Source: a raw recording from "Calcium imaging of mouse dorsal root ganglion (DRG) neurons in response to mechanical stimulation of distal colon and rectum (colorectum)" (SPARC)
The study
The authors image mouse DRGs still connected to the excised colorectum, to characterise how colorectal sensory neurons respond to mechanical and chemical stimuli and where these neurons lie in thoracolumbar and lumbosacral ganglia.

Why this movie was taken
It is one of many recordings across animals, ganglia and stimuli, not chosen for what it shows. It films the L1 DRG of a male mouse, 22.8 weeks, zymosan group (treatment not detailed in the record). The file name indicates mucosal shear, fluid flow along the colorectal lining (20-30 ml/min in the record); onset times are not recorded. VGLUT2 sensory neurons express GCaMP6f (brighter when calcium rises); only a small share of a ganglion's neurons serve the colon. Live ex vivo, widefield. Top: fluorescence as deposited, reduced in size. Bottom: same field, aligned, lightly smoothed, showing each spot's rise over its baseline relative to its surroundings (black none, white 4%). It hides field-wide changes; focus shifts, movement or debris can light it up, and rings or crescents are probably dust. 175 frames, listed as 0-34.8 s, one kept in 12, so brief events can be missed. Scale unknown; the record's pixel size and frame rate do not fit this file.

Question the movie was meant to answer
Do any neurons in this ganglion change their calcium signal during mucosal shear, and if so which, when and how?

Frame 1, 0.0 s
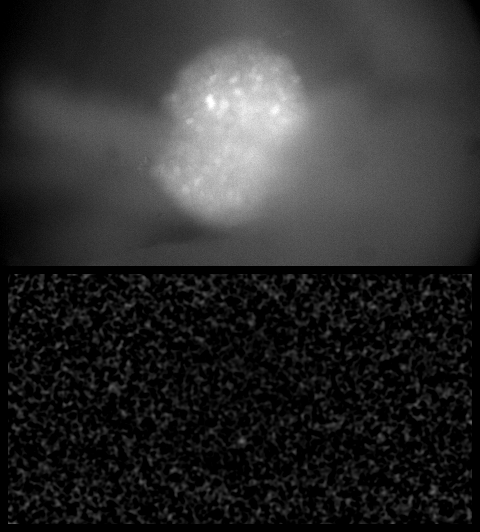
This is an L1 dorsal root ganglion, a cluster of sensory cell bodies still wired to the excised colorectum. Each neuron sends one axon branch to the periphery and another toward the spinal cord; the dim band leaving one side of the ganglion is probably a nerve or root carrying such axons. In colonic afferents generally, deformation of the lining opens mechanosensitive channels at the endings, and spikes travel toward the cord. When those spikes invade the soma, voltage-gated calcium channels open and GCaMP6f brightens, rising quickly and decaying more slowly. Shear along the mucosa therefore tests whether any VGLUT2 neurons here serve endings that sense flow. Few should, since most L1 neurons supply other tissues.

The ganglion is largely quiet now. Many rounded somata glow above a diffuse haze from out-of-focus cells, and a few are much brighter, but steady brightness reflects reporter expression, resting calcium and depth as much as firing. Relative to baseline, only one compact spot, within the lobe farther from the brightest somata, stands slightly above the noise. It may be a neuron with mildly raised calcium, perhaps spontaneously active, but one frame cannot establish that or link it to shear, whose onset is unknown.

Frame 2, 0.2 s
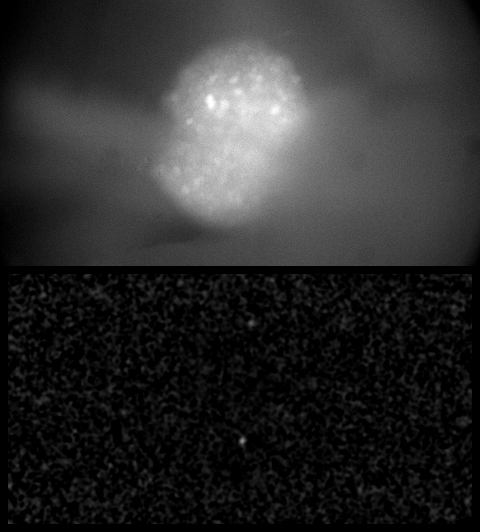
The neuron in the lobe away from the brightest somata now looks more likely to be active. The same compact, soma-sized spot has persisted and risen clearly above its baseline while the surrounding speckle has faded, which random noise would not readily do. Calcium is probably still entering this cell faster than pumps and buffers clear it, as when a few spikes reach a soma and GCaMP6f signal builds up. Its calcium was already slightly raised in the first frame, so the rise probably began before or at the start of the recording.

A second, fainter spot has appeared near the outer edge of the other lobe, but one weak appearance does not yet establish a response. The remaining somata show no comparable rise, so any activity is confined to very few cells. Without a known flow onset, spontaneous firing and shear-evoked firing remain equally possible, and the uncertain frame rate prevents a reliable rise time.

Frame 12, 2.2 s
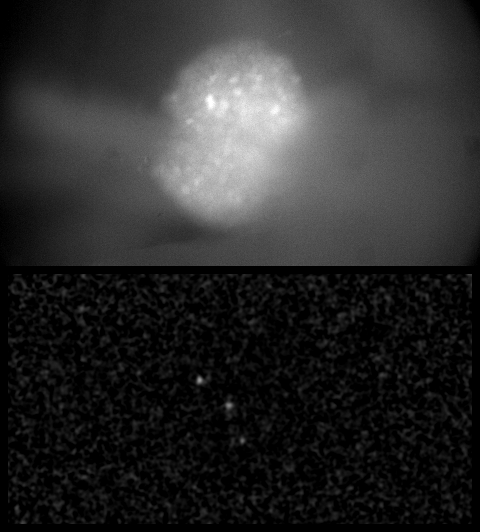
Activity has passed from one neuron to a small, scattered group. The first neuron's calcium peaked around 0.6-0.8 s and then declined, leaving only a faint signal now, so extrusion and buffering probably outpaced entry once a short burst ended. The outer-edge spot recurred weakly until about 1.8 s before fading, which makes it a more credible neuron than it first seemed.

Three further soma-sized spots were absent at 1.2 s and present by 1.6 s: one among the bright somata, one toward that lobe's side and one near the waist between lobes. The first has already faded, whereas the other two have brightened, as if their firing lasted longer or restarted.

Their near-simultaneous onset could reflect a shared input such as shear reaching several endings, but coincident spontaneous firing or slight tissue movement could also produce it. The differing time courses argue somewhat against movement alone. Most somata remain unchanged.

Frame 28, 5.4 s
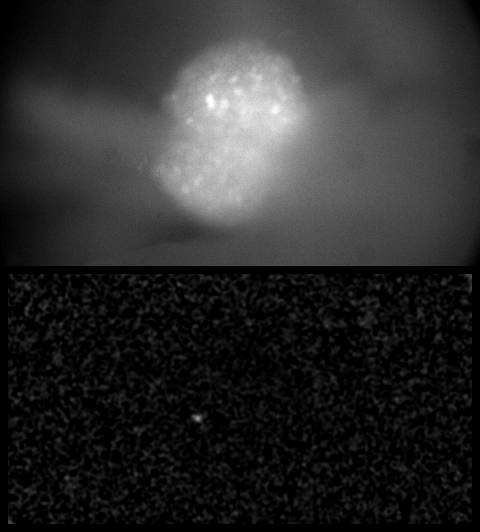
Activity falls away and then returns in a single cell, just as the tissue starts to move. A soma-sized spot near the waist, on the ganglion's nerve side, first stood out at 2.8 s with the earlier group, faded by 3.8 s, returned weakly at 4.8 s and jumps at 5.4 s to become the only clear signal. Repeated rises at one site suggest separate bursts in one neuron, with calcium pumped out between them.

The neuron toward the bright lobe's side and the mid-waist one weakened from 2.8 s and partly recovered at about 4.0-4.6 s, while the one among the bright somata flickered at 2.8 and 4.0 s; all are near baseline by 5.4 s, and the first neuron faded away too. Such brief, small transients fit a few spikes rather than sustained discharge. They came while the ganglion lay still, so they look spontaneous or driven by something other than a mechanical step.

At 5.4 s, with the waist cell's jump, the whole ganglion begins to shift, perhaps pulled through its nerve as flow starts in the colon. Movement could therefore add to this rise, although no other soma lights up with it. The other somata show no clear rise.

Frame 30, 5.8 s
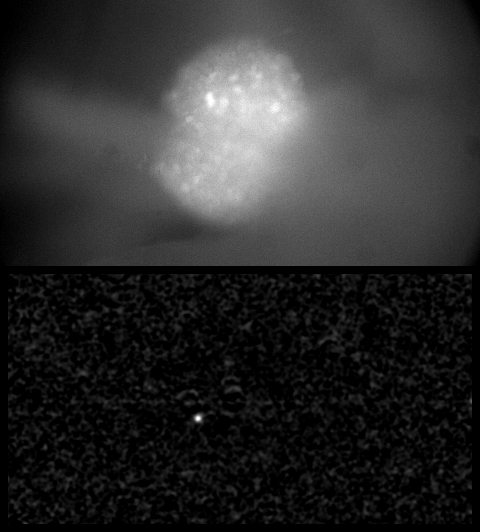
The neuron near the waist takes up calcium steeply just as the ganglion is displaced. Its signal climbs at each step from 5.4 to 5.8 s to the top of the display range, about 4% above baseline, making this the strongest rise so far. A climb over several frames fits spikes arriving faster than pumps and buffers can clear the calcium each one admits, so this probably reflects a longer or faster burst than the earlier flickers.

After five seconds of stillness the whole ganglion jumps by roughly a quarter of a soma's width between 5.2 and 5.6 s, and faint arcs, probably dust, appear against the aligned tissue. A second shear recording of this ganglion jumps by the same amount at the same nominal time, and its two distension recordings and another animal's L2 ganglion under shear also first move then. This is therefore probably the moment the stimulus begins, tugging the ganglion through its nerve; a published preparation of this kind delivers flow through computer-controlled valves (PMC6513768).

The calcium rise and the jump coincide to within a frame or two, so timing alone cannot separate a shear response from movement. The rise is compact and at a site that had flickered before, which favours real calcium entry. No other soma joins in, so any immediate response is confined to this one cell.

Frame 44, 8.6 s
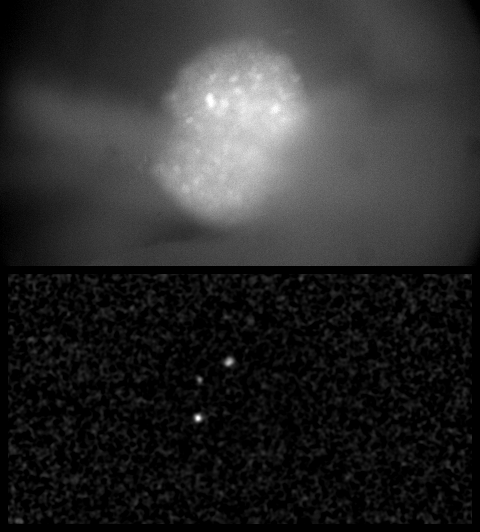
Firing now seems to be sustained in the waist neuron, and two bright-lobe neurons that were active before the tissue jump come back. The waist neuron's calcium stays raised throughout, dipping around 6.6 and 7.6 s but recovering each time and remaining near the top of the range at 8.6 s. Partial decay followed by renewed rise suggests repeated bursts arriving before pumps and buffers have cleared the previous load. The ganglion has by now slid more than halfway back to its starting position while this signal rose and fell on its own schedule, so tissue movement is a poor explanation for it.

The neuron among the bright somata and the one toward that lobe's side, both seen at about 2 s, reappear faintly at 7.4-7.8 s. The side one then strengthens gradually, whereas the other surges to a strong signal by 8.6 s. They stay compact at their earlier sites, so these are probably neurons taking up calcium again.

Their return about 2 s after the jump could mean that flow has reached their endings or that they need longer drive. Because both also fired before the jump, independent spontaneous bursting fits as well. Most somata still show no rise.

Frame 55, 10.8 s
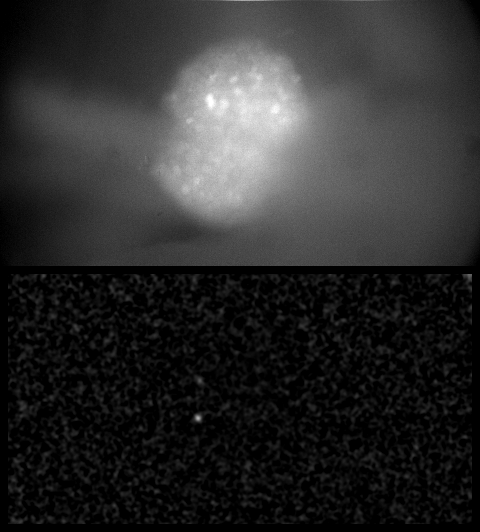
The three active neurons now diverge: one completes a single large transient while another keeps being re-driven. The neuron among the bright somata peaks near 9.0 s, falls by more than half by 9.8 s, hovers until about 10.2 s and is lost in the noise by 10.8 s. A fast rise and slower fall fit one main burst, perhaps with a few late spikes, followed by calcium clearance and GCaMP6f unbinding; in DRG somata recorded this way the signal usually returns to baseline within 1-2 s (PMC6513768).

The waist neuron instead dips around 9.4 s, recovers to near the top of the range by 10.0-10.4 s and weakens again by 10.8 s, so it is probably still firing in repeated bursts. The cell toward the bright lobe's side peaks at about 9.2-9.6 s, holds on, then fades, perhaps from sparser firing.

The ganglion has meanwhile settled, so these separate time courses are unlikely to come from movement. They could reflect endings that adapt at different rates to steady flow, but independent spontaneous firing fits too. No further soma joins.

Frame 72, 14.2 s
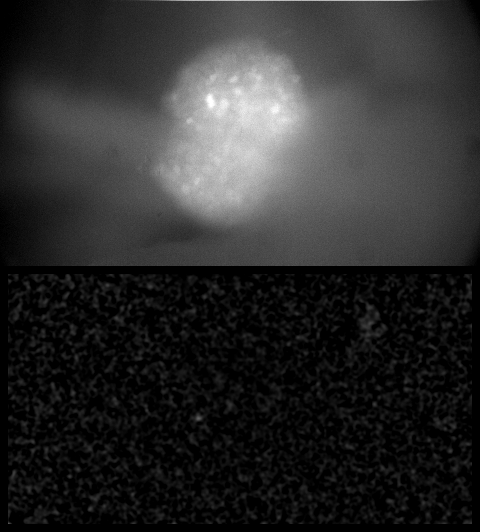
Activity narrows to the waist neuron, which is still bursting but now lets its calcium fall further between bursts. Its signal drops to a faint trace by 11.4 s, rebuilds through 12.0 and 12.4 s to a strong peak near 13.0 s, then falls by 13.6 s and is weak again at 14.2 s. Earlier the cell stayed raised between peaks, so a near-complete fall suggests a longer pause, in which pumps and buffers clear most of the load before spikes return. Its drive is probably becoming more intermittent, perhaps because its ending is adapting to steady flow, although spontaneous burst firing would look the same.

The cell toward the bright lobe's side fades slowly into the noise after about 12.4 s. The neuron among the bright somata flickers weakly at 12.6-12.8 s, probably on a few spikes, and no new soma joins. A broad, faint patch appears by 14.2 s, but it lies outside the ganglion and is probably drifting debris or background, not a neuron. One strongly bursting cell with a single flicker elsewhere gives no sign of a population response to shear here.

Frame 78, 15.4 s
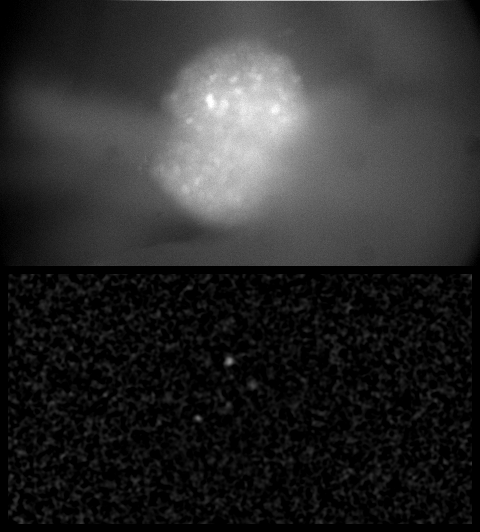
Activity spreads again, with one new neuron and two returning ones becoming active in sequence. The waist neuron's calcium fades from 14.2 s and is lost by about 14.8 s, so clearance finished the last transient. By 15.4 s the cell is distinctly bright again, having shown almost nothing at 15.2 s, which fits a fresh burst with fast calcium entry.

Meanwhile a soma-sized spot in the lower part of the bright lobe, not seen before, appears at 14.8 s and holds a low level, probably sparse firing. The neuron among the bright somata, which gave the large transient near 9 s, returns weakly at 15.2 s and is the strongest signal at 15.4 s. A fainter spot at the mid-waist neuron's earlier site is too weak to count as a new burst.

Onsets clustered within about 0.6 s could mean a change in flow reached several endings, though chance overlap of spontaneous bursts remains possible. The ganglion does not shift here as it did at 5.4 s, which argues against movement and gives no sign of a fresh mechanical step. The patch outside the ganglion narrowed and vanished by 15.0 s, which supports debris.

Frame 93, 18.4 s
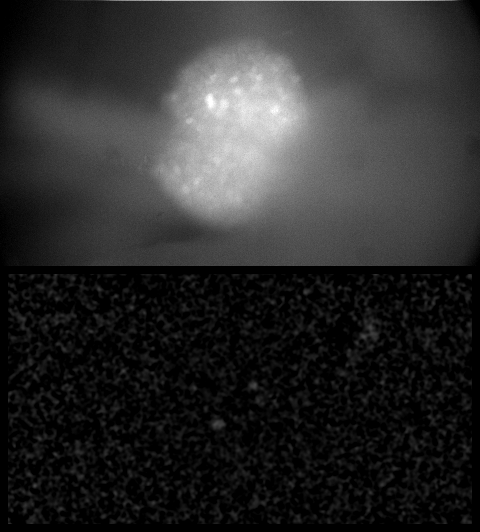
The active neurons now take turns instead of building a shared response. The cell low in the bright lobe, which had held a low level, climbs through 16.0 s to the strongest signal at 16.4-17.0 s, then decays and is nearly lost by 18.0 s, with a weak return by 18.4 s. This suggests its sparse firing grew into a burst before calcium was cleared. The waist neuron dips at 16.0 s, returns by 16.4 s, persists to 17.6 s and then fades. The neuron among the bright somata drops out at 16.8 s, is back by 17.2 s and is lost by 18.4 s.

The mid-waist site strengthens slightly at 16.0 s before disappearing. Since it was also active near 2 s, it is probably a neuron giving another small burst. By 18.4 s a new spot stands out in the farther lobe, too recent to call a response.

The ganglion is still, and these offset rises argue against common movement. Repeated bursting could reflect fluctuating shear or independent spontaneous firing; no lasting, synchronous recruitment follows the probable flow onset at 5.4 s. The patch outside the ganglion has returned and is probably debris again.

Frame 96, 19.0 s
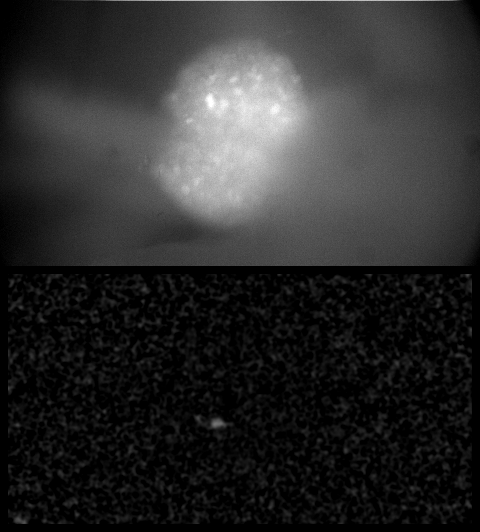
A neuron in the farther lobe is now the active one, and its persistence answers the doubt I raised at 18.4 s. Its signal stays at the same site through 18.6 and 18.8 s, then strengthens by 19.0 s to become the clearest rise within the ganglion. Spikes are probably arriving faster than this cell can clear calcium, in a burst just building. It lies several soma widths from the neuron active at the start of the recording, so it is a different cell.

The neuron among the bright somata is lost by 18.6 s and the one low in that lobe fades by 18.8 s, ending their latest brief transients. One cell rising as others fall again fits independent drive more than a shared flow response.

At 19.0 s a faint spot appears beside the rising cell. It sits at the waist neuron's own site, so that neuron is probably giving one more weak burst. The main signal looks wider than a single soma, but the ganglion is not moving, so displacement is unlikely to inflate it; two adjacent cells may be contributing. The patch outside the ganglion has vanished.

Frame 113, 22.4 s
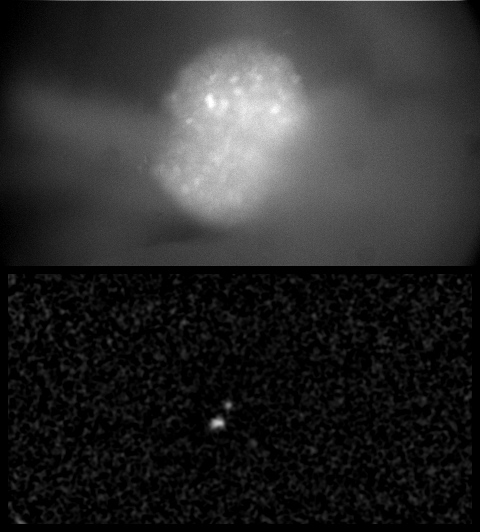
The neuron in the farther lobe moves from a building burst into sustained activity. Its signal brightens through 19.6 and 20.2 s, then stays high from about 20.6 to 22.4 s with no clear fall. A gradual climb to a plateau suggests continued spiking, with calcium entry coming to match clearance by pumps and buffers, unlike the earlier transients that rose and decayed. Its outline stays wider than a single soma throughout, so the plateau may combine two neighbouring cells.

By 22.4 s the mid-waist neuron, active near 2 s and weakly near 16 s, is bright again, having been at baseline until 22.0 s. A fainter spot deeper in the farther lobe is just emerging and too weak to count.

The neuron among the bright somata gives a brief flicker at 19.6-19.8 s, and the waist neuron's weak burst has ended by 19.6 s, after which it stays quiet. Steady firing in one cell could reflect a slowly adapting ending under shear, but ongoing spontaneous discharge would look the same.

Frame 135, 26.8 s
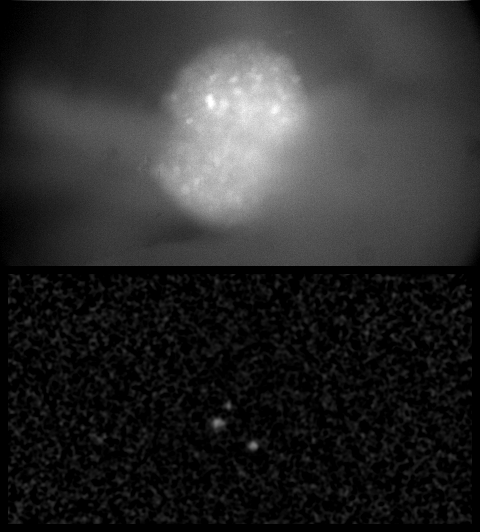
Three neurons now fire together for several seconds, the longest overlap so far. The farther-lobe neuron holds its plateau with little decline until about 26.0 s, so calcium entry still roughly balances clearance. The mid-waist neuron stays active from 22.4 s to beyond 25.4 s, with peaks near 23.0 and 24.4 s, before weakening: a much longer discharge than its bursts near 2 and 16 s. The spot deeper in the farther lobe, which I judged too weak to count, was the start of a real rise: it is clear by 23.2 s, brightens at 23.8 s, dips, and peaks at 26.0 s, as if a second burst added to calcium left from the first. It sits beside, but not on, the site of the neuron active at the start.

By 26.8 s all three signals are lower together, the deeper cell's falling most. The ganglion holds its position, so sideways movement is not dimming them, though a slight focus change is harder to exclude. A common drive could be weakening. The bright-lobe cells and original waist neuron remain near baseline, so overlapping spontaneous bursts in a few cells are still possible.

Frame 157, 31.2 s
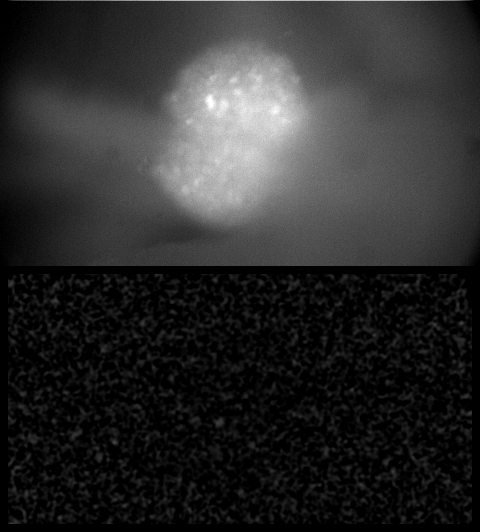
The shared activity breaks up, but not all at once, and the ganglion returns almost to baseline. The deeper farther-lobe neuron fires again first: its signal leaps between 27.0 and 27.6 s, stays near the top of the range at 28.2 s, dips, rises again at 29.2 s, then falls to a trace by 30.4 s. Fast rises and slower decays fit renewed bursts followed by calcium clearance.

At 27.2 s, as that rebound begins, the ganglion makes a small sudden step back toward its starting position. The companion shear recording of this ganglion steps at the same nominal time, so this probably marks the flow stopping. The rebound could be a response to that change, or chance. The plateau neuron only pauses in its decline near 28 s and thins out to a faint trace at 31.2 s, and the mid-waist neuron is lost by 28.2 s, so the step did not lift every signal.

A previously quiet spot at the nerve-side edge of the bright lobe, well away from the waist neuron, appears at 27.0-28.4 s and again near 30.0 s. The neuron among the bright somata flickers at 28.2, 29.0 and 30.4 s. Firing that outlasts the presumed stop suggests afterdischarge or activity that does not depend on flow.

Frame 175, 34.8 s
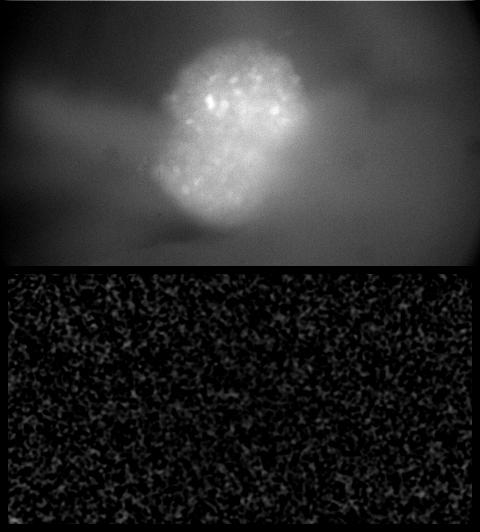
Three neurons become active again, but only one goes on to fire a strong second burst before the recording ends. By 31.8 s signals have risen within about half a second of one another in the neuron among the bright somata, the waist neuron and the deeper farther-lobe neuron that fired around 28 s. The waist neuron fades by about 33 s, while the bright-somata cell holds a low level until then. The deeper cell dims by 32.4 s, climbs through 33.0 s to a solitary peak at 33.6 s and falls sharply by 34.2 s, as expected when spikes stop and calcium is cleared. The bright-somata cell flickers once more near 34.4 s.

The ganglion does not move here, and flow has probably already stopped, so this near-joint onset is not obviously tied to a mechanical change. At 34.8 s no soma stands out, but the last frame is noisier, so weak activity could be hidden.

Overall, a few neurons showed small, repeated and mostly staggered calcium rises, while most somata showed none. Only the waist neuron's large rise began with the tissue jump that probably marks flow onset. Because cells fired before that jump and after the presumed stop, shear-evoked firing cannot be cleanly separated from spontaneous bursting.

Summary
In this L1 ganglion, spikes from peripheral axons, or arising within the ganglion, can invade sensory somata and open calcium channels, so GCaMP6f brightens until pumps and buffers clear the load. Only about ten sites did this visibly, and the active set kept changing. One farther-lobe neuron rose and fell in the first 2-3 s, with small transients in bright-lobe and waist cells. At 5.4 s the whole ganglion jumped, probably because flow began, and a waist neuron on the nerve side rose steeply with it. That cell stayed raised to about 10.5 s, then burst with deeper dips until about 17.5 s. Bright-lobe neurons fired at about 8-10 s and 15-18 s. A different farther-lobe neuron rose from about 18 s to a plateau at 20.6-26 s, overlapping the mid-waist neuron and a deeper one. A small step back at 27.2 s probably marks flow stopping; the deeper cell rebounded with it and fired again at 31.8 and 33.6 s. These times are nominal because the frame rate is uncertain.

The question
Partly. Several probable VGLUT2 neurons changed calcium during the likely flow period of about 5.4-27.2 s: the waist neuron at once, bright-lobe neurons at 7.4-10 and 15-18 s, and the farther-lobe, mid-waist and deeper cells at 18-27 s. The flow times are inferred: a second shear recording of this ganglion jumps and steps back at the same nominal times, and its distension recordings first move at 5.4 s too. The waist neuron is the best candidate for an immediate response, but it also flickered before the jump, so movement or spontaneous firing is not excluded as a contributor. The deeper cell is the best candidate for a delayed one. Most somata showed no rise. Several cells fired before the jump or after the presumed stop, field-wide changes are hidden, and nothing here identifies these cells as colonic afferents.

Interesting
1. The waist neuron peaked about 1.2-1.6 s apart at first (near 6.0, 7.2, 8.6 and 10.2 s), then at 13.2 and 15.6 s as its peaks shrank. This could be a response to flow that adapts, or intrinsic bursting; a soma at the matching site also burst in the distension recordings. Mucosal afferents are generally silent at rest, fire briefly and are rare in the mouse splanchnic pathway that L1 serves (PMC6288476), so this is not a textbook mucosal afferent. Confidence is moderate for the slowing, low for its cause. Test: analyse every frame against the valve signal, and repeat flow steps with no-flow controls.

2. The deeper farther-lobe neuron may prefer shear. A soma at the matching site burst from about 16 s in the other shear recording of this ganglion and stayed flat in both of its distension recordings. A delay of more than 10 s after flow onset is long for direct mechanical gating and might reflect slow contraction, chemical release or chance. Confidence is low to moderate. Test: alternate shear and distension repeatedly at one focal plane, with retrograde labelling from the colon.

3. Cells close together near the waist and in the farther lobe were active together at 22-27 s, and the plateau signal is wide enough to hold two adjacent cells. Shared input, or coupling through satellite glia, which strengthens in colonic inflammation (PMC4602093), could do this; so could local vascular movement, which drives clustered firing in injured ganglia (PMC12140901), or chance. The plateau site also rose late in both distension recordings but not in the other shear one, so it is not shear-specific. Confidence is low. Test: higher-resolution imaging, gap-junction blockers, and comparison with saline animals.

